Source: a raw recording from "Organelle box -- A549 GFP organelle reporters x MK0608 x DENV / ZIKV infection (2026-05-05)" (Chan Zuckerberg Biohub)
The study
Live human lung adenocarcinoma A549 cells carrying one GFP organelle marker (SEC61B, TOMM20 or G3BP1) and one mCherry virus reporter were filmed with or without dengue or Zika virus, and with MK-0608, a blocker of viral genome replication, or its solvent DMSO.

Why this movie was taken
It is one field of many in a systematic collection, from uninfected DMSO well B2, a control for the infected and drug-treated wells. Top left: GFP-SEC61B (endoplasmic reticulum), maximum projection that may not span the whole cell depth. Top right: label-free phase, one plane. Bottom left: mCherry pAL40, a dengue infection sensor; from general knowledge, such sensors are ER-anchored and move into the nucleus when cut by the viral protease. Bottom right: merge, GFP green, mCherry magenta. Spinning-disk confocal, 0.353 µm per pixel, only 4 frames at 0, 6, 12 and 18 h after the first; cells can move, divide or detach unseen between them. Fixed contrast, gamma 0.7; bright parts can saturate. No correction for bleaching, drift or focus. Fields of one well may overlap.

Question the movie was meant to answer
Without virus or drug, how do the cells, the ER marker and the sensor's brightness and location look over 18 h, and does anything change?

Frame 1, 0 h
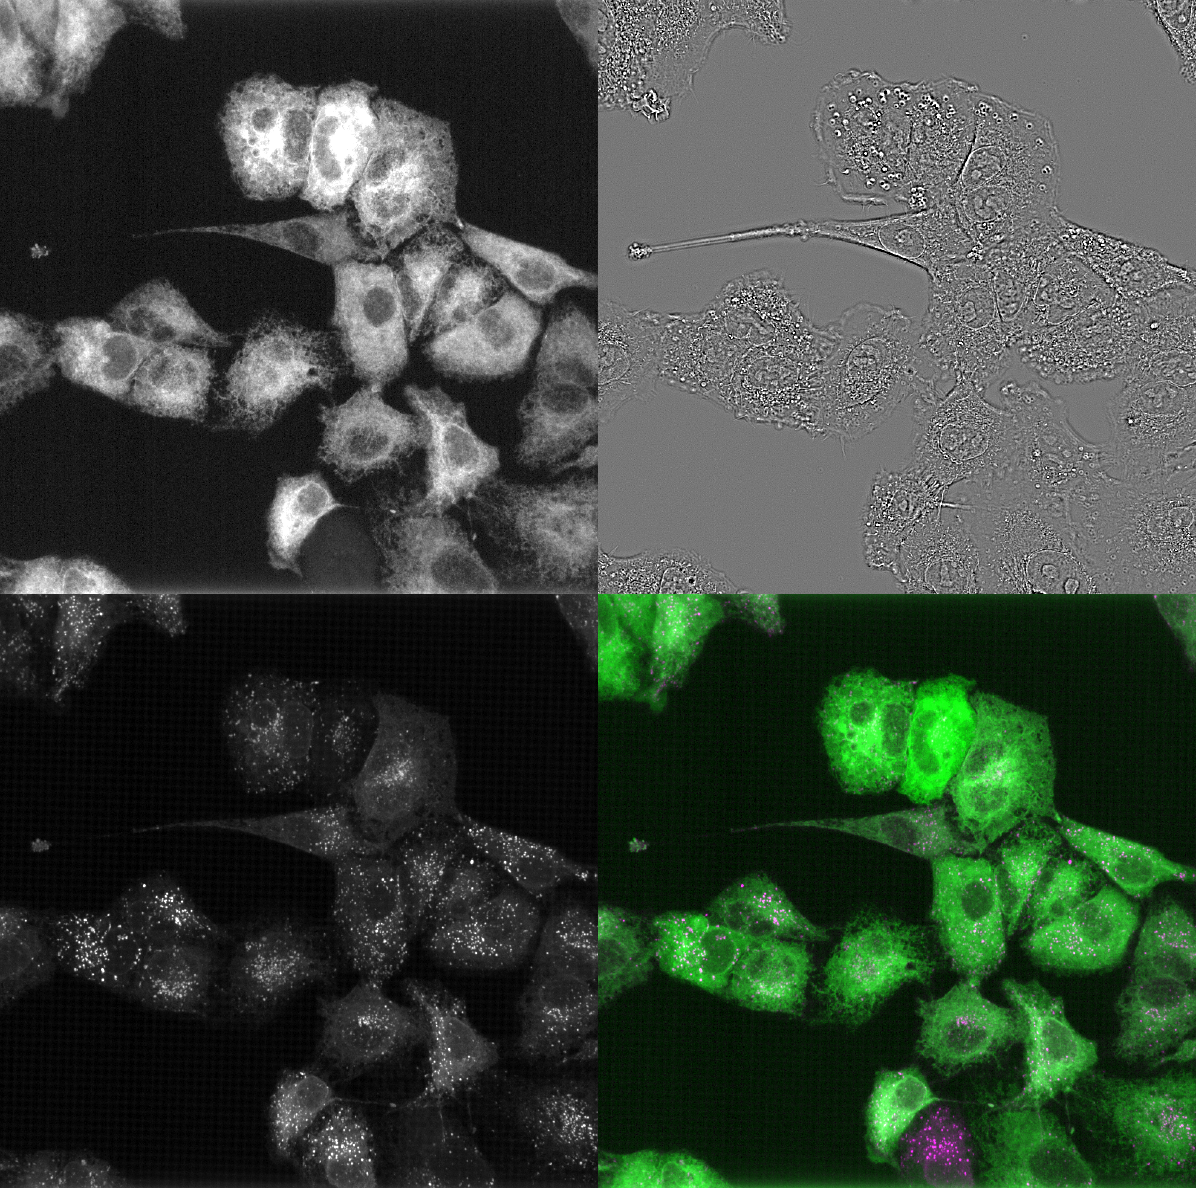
These A549 cells, an epithelial-like lung cancer line, are growing uninfected as islands on bare substrate, which leaves room to spread, migrate and divide. SEC61B, a subunit of the channel that passes new proteins into the ER, marks the membrane network where dengue would make its proteins and copy its genome. The pAL40 sensor probably sits in that same membrane until viral protease frees its mCherry to enter the nucleus, the principle of a related ER-anchored reporter (PMC9640912). With neither virus nor drug, this field tests how stable both reporters are on their own.

The ER looks intact: it is dense around nuclei, thins into separate tubules at the flat edges of spread cells, and leaves nuclei dark. The two reporters are expressed independently: one cell almost lacks SEC61B while carrying plenty of sensor, and the brightest SEC61B cell has little sensor. The sensor forms a faint cytoplasmic haze, which also traces some nuclear rims, plus many puncta, often near the nucleus. No nucleus clearly outshines its cytoplasm, as expected for uncut sensor. The puncta may be mCherry in lysosomes, where it stays fluorescent (PMC3931630), or aggregates; no marker here decides. One cell extends a long thin process, probably a retraction tail or protrusion. Cells in the upper cluster carry refractile vesicles roughly 2 µm across, possibly vacuoles or lipid droplets, so such structures occur without infection.

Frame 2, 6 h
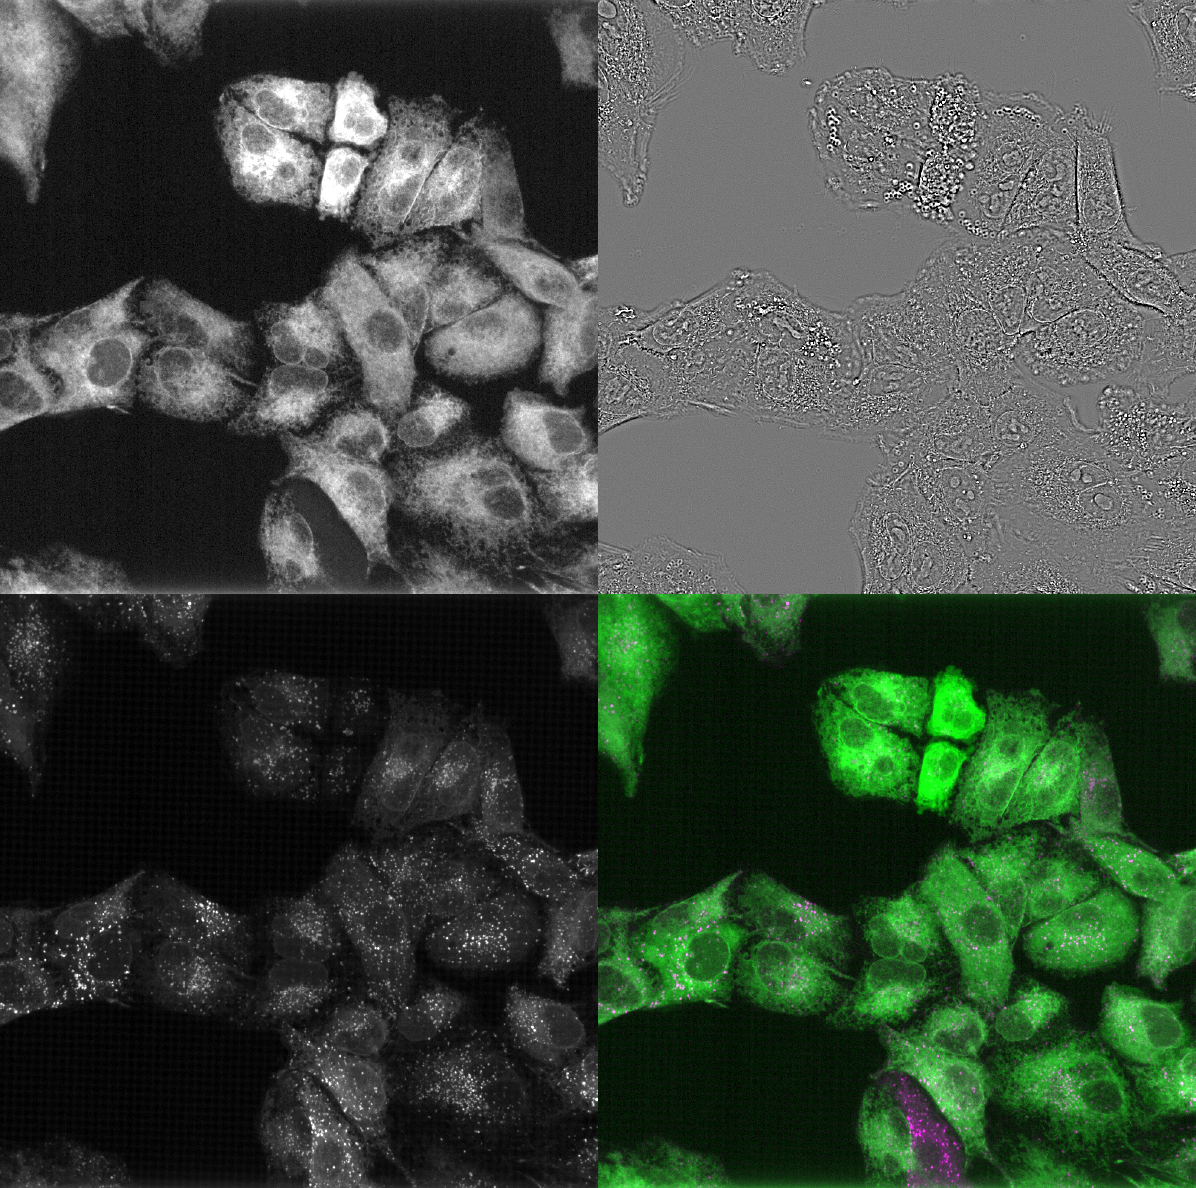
The uninfected cells are cycling and crawling, and the separate islands are joining; they now cover about 64% of the field, up from 57%. In the upper cluster three cells appear to have become six. The brightest SEC61B cell is replaced by two smaller, compact, equally bright neighbours, and the cells flanking it on either side are each replaced by two with a straight border between them. Unseen mitoses are the likeliest cause: the flanking pairs hold about as much total sensor as the cells they replaced, as partition between daughters predicts. The bright pair holds only about 60% of its predecessor's sensor. Lower down, a lone spread cell has given way to a pair whose nuclei face each other, also probably sisters; one has a small extra nuclear lobe or micronucleus, so irregular nuclei arise without virus. The long process is gone, retracted or pulled in as its cell moved, and cells now bridge the gap to the left-hand group.

SEC61B still forms nuclear rims and peripheral tubules, so division and migration leave the network intact. The SEC61B-poor cell has elongated between neighbours but keeps its low level. Sensor remains in puncta and haze, with no clear nuclear accumulation. Vesicles have thinned in the upper left cells and crowd the bright pair, partly because those cells are compact, so these bodies or their host cells rearrange within hours.

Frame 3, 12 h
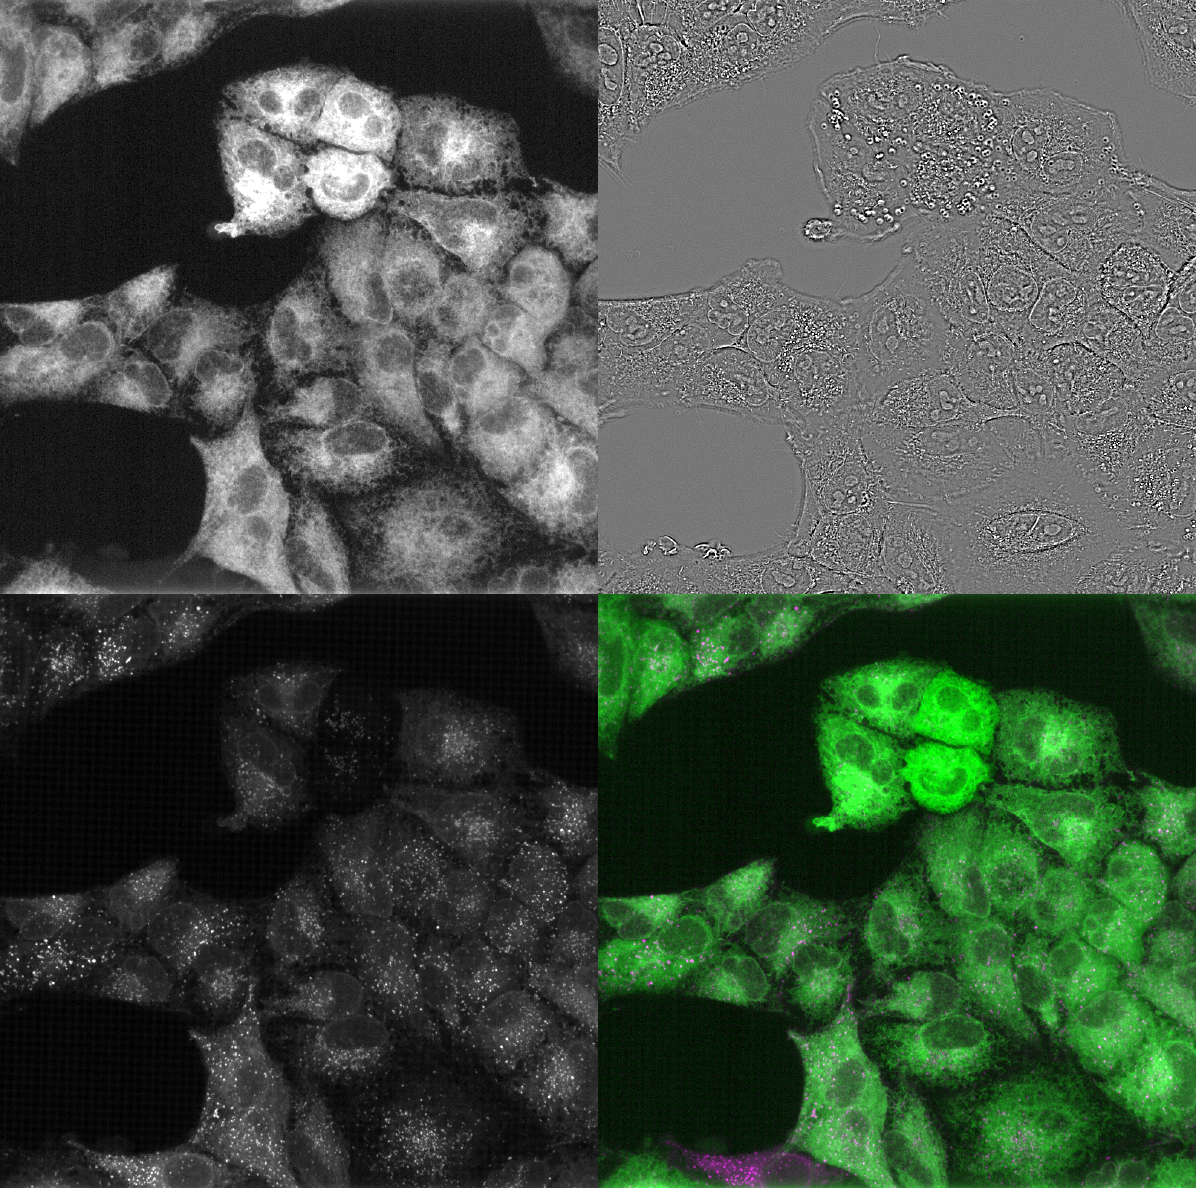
The uninfected cells keep spreading and probably multiplying, turning the joined islands into a more continuous sheet that covers about 72% of the field. The right-centre packs more nuclei into the same area, though inward migration would do this too. Along the lower gap, SEC61B-positive cytoplasm with two nuclei has spread onto free substrate, probably two cells pressed together. Below, a broad cell holds two nuclei that meet along a straight line; a similar cell stood nearby at 6 h, so it is probably binucleate. The SEC61B-poor, sensor-rich cell now probably lies along the gap's lower border.

The likely bright sisters have spread, together covering about three-quarters more area than at 6 h, consistent with respreading after division. They keep high SEC61B and their vesicles. One has a curved nucleus, the other two nuclear profiles: irregular nuclei again without virus. Their left neighbour has concentrated ER beside its nucleus and draws out a short tail, perhaps a retracting edge.

Elsewhere the ER keeps its rims and peripheral network. The bright pair is losing its sensor: its haze has fallen to about a third of the predecessor's at 0 h and its puncta by less, while the left neighbours' haze has held. Strong SEC61B with so little haze argues against GFP bleed-through, and the unequal loss suggests that puncta and haze are separate pools. No nucleus clearly accumulates sensor.

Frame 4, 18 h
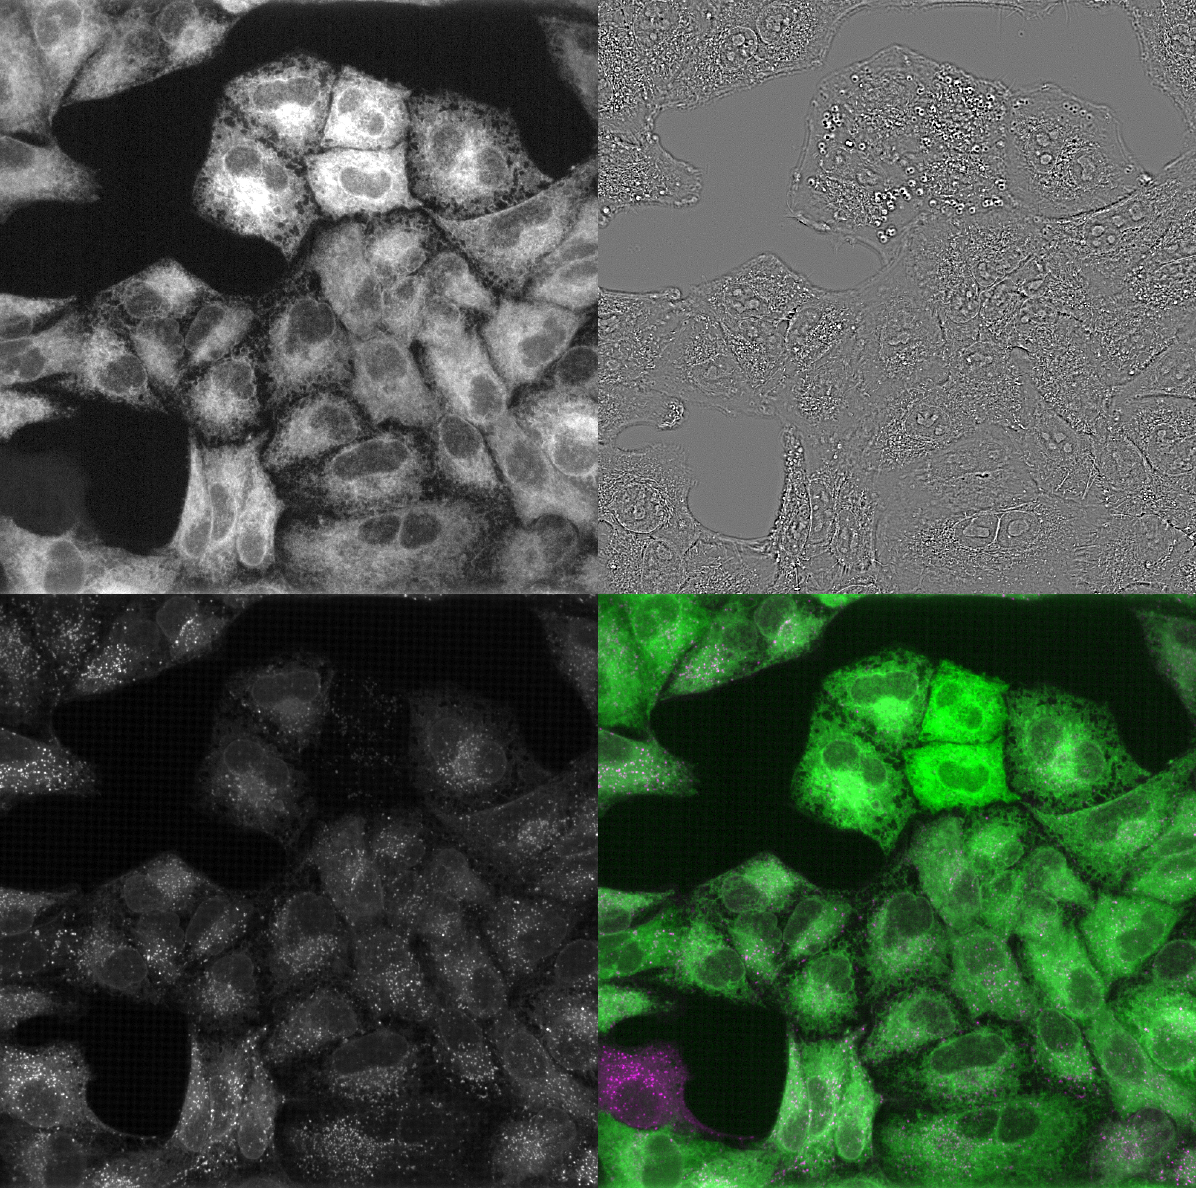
The uninfected cells are still closing their gaps by crawling and spreading, and now cover about 81% of the field. The SEC61B-poor, sensor-rich cell has moved onto free substrate in the lower gap, trailing a thin process along its border. Keeping that mismatch through 18 h supports a stable expression difference. A SEC61B-positive cell now extends into the upper gap from the left. The likely bright sisters have settled into polygonal shapes with straight shared borders, and their left neighbour has lost its tail and respread.

Beside the lower gap, three narrow cells with their own ER rims stand where two nuclei lay, after an unseen division or a neighbour's arrival. Below, the broad cell still holds its two touching nuclei, which makes a stable binucleate cell likelier than one about to separate.

Peripheral ER is perforated by dark holes. SEC61B thins at some vesicles, but most holes have none, so most are probably the open mesh of the network. The brightest sensor puncta are about 20% dimmer than at 0 h, yet the haze has not fallen, so uniform bleaching or defocus alone fits poorly; turnover is possible. The bright pair has lost most of both. Sensor is not absent over nuclei, but its level there stays near 0.8 of the surrounding ER, as at earlier times. In this control, then, cells rearrange extensively, ER organisation holds, and nuclei do not gain sensor.

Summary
These uninfected A549 cells lived as a growing, migrating epithelial-like population while their ER kept its basic organisation. SEC61B marked the translocon-bearing membrane around nuclei and in peripheral tubules. The sensor formed a cytoplasmic haze and many puncta. At 0 h the cells stood in islands covering about 57% of the field, one of them drawn into a long process. By 6 h that process was gone, the islands were bridging, and three cells of the upper cluster had been replaced by about six, probably daughters; two of these were the brightest in SEC61B. By 12 h nuclei were more densely packed on the right, cells had spread along the lower gap, and a broad, probably binucleate cell was clear. By 18 h the bright pair had flattened into polygons with straight shared borders, other cells had moved into the remaining spaces, and cells covered about 81% of the field. A SEC61B-poor, sensor-rich cell appeared in every frame, most likely the same cell or its descendant. Division and migration both probably filled the field, but six-hour intervals hid mitoses and left many identities uncertain.

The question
The movie answers largely for this well. In all four frames SEC61B forms perinuclear ER and a peripheral network, with no field-wide collapse or clumping, although its level varies widely between cells. Sensor over nuclei is not zero but stays near 0.8 of the surrounding ER throughout, so there is no sign of sensor cleavage. Cell density, shape and position change. So does the sensor: its brightest puncta dim by about 20% over 18 h while its haze does not fall. Three other fields of this well (20–30% dimmer) and one uninfected drug-treated field (about 30%) do the same, so fading puncta are normal drift here and should not be read as a virus or drug effect. Haze that holds up makes uniform bleaching or defocus unlikely as the only cause; turnover remains possible. These fields share one well or one experiment, so they cannot set a false-positive rate.

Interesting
First, sensor puncta and haze seem to be separate pools. Field-wide, puncta dim while haze does not; in the bright SEC61B pair, haze falls about five-fold from 0 to 18 h and puncta about two-fold. Elsewhere the haze often outlines nuclei, as an ER-envelope protein would. The puncta may be lysosomal mCherry, which persists there (PMC3931630), or autofluorescence; confidence is moderate for two pools, low for lysosomes. LAMP1 staining, bafilomycin and sensor-free cells would test this.

Second, vesicles of roughly 2 µm persist in the upper cluster and crowd the likely sisters. Some sit where SEC61B is thin, but most holes in the ER have no vesicle. They could be vacuoles or lipid droplets, or lamellar bodies, which A549 cells make in long-term culture (PMC5085087). Their presence is clear, their inheritance only probable. Lipid and acidic-compartment dyes with frequent imaging would decide.

Third, the reporters can diverge in both directions and over time. The SEC61B-poor cell stays sensor-rich, while the bright lineage falls to roughly 40% of its starting total sensor as its SEC61B total does not fall. Dilution by division would spare the total, so sensor is probably being lost faster than it is made; silencing is likeliest, and competition between ER-targeted proteins is possible. The loss is clear if the lineage is right, its cause uncertain. Sorted clones with reporter mRNA measurements would test it.

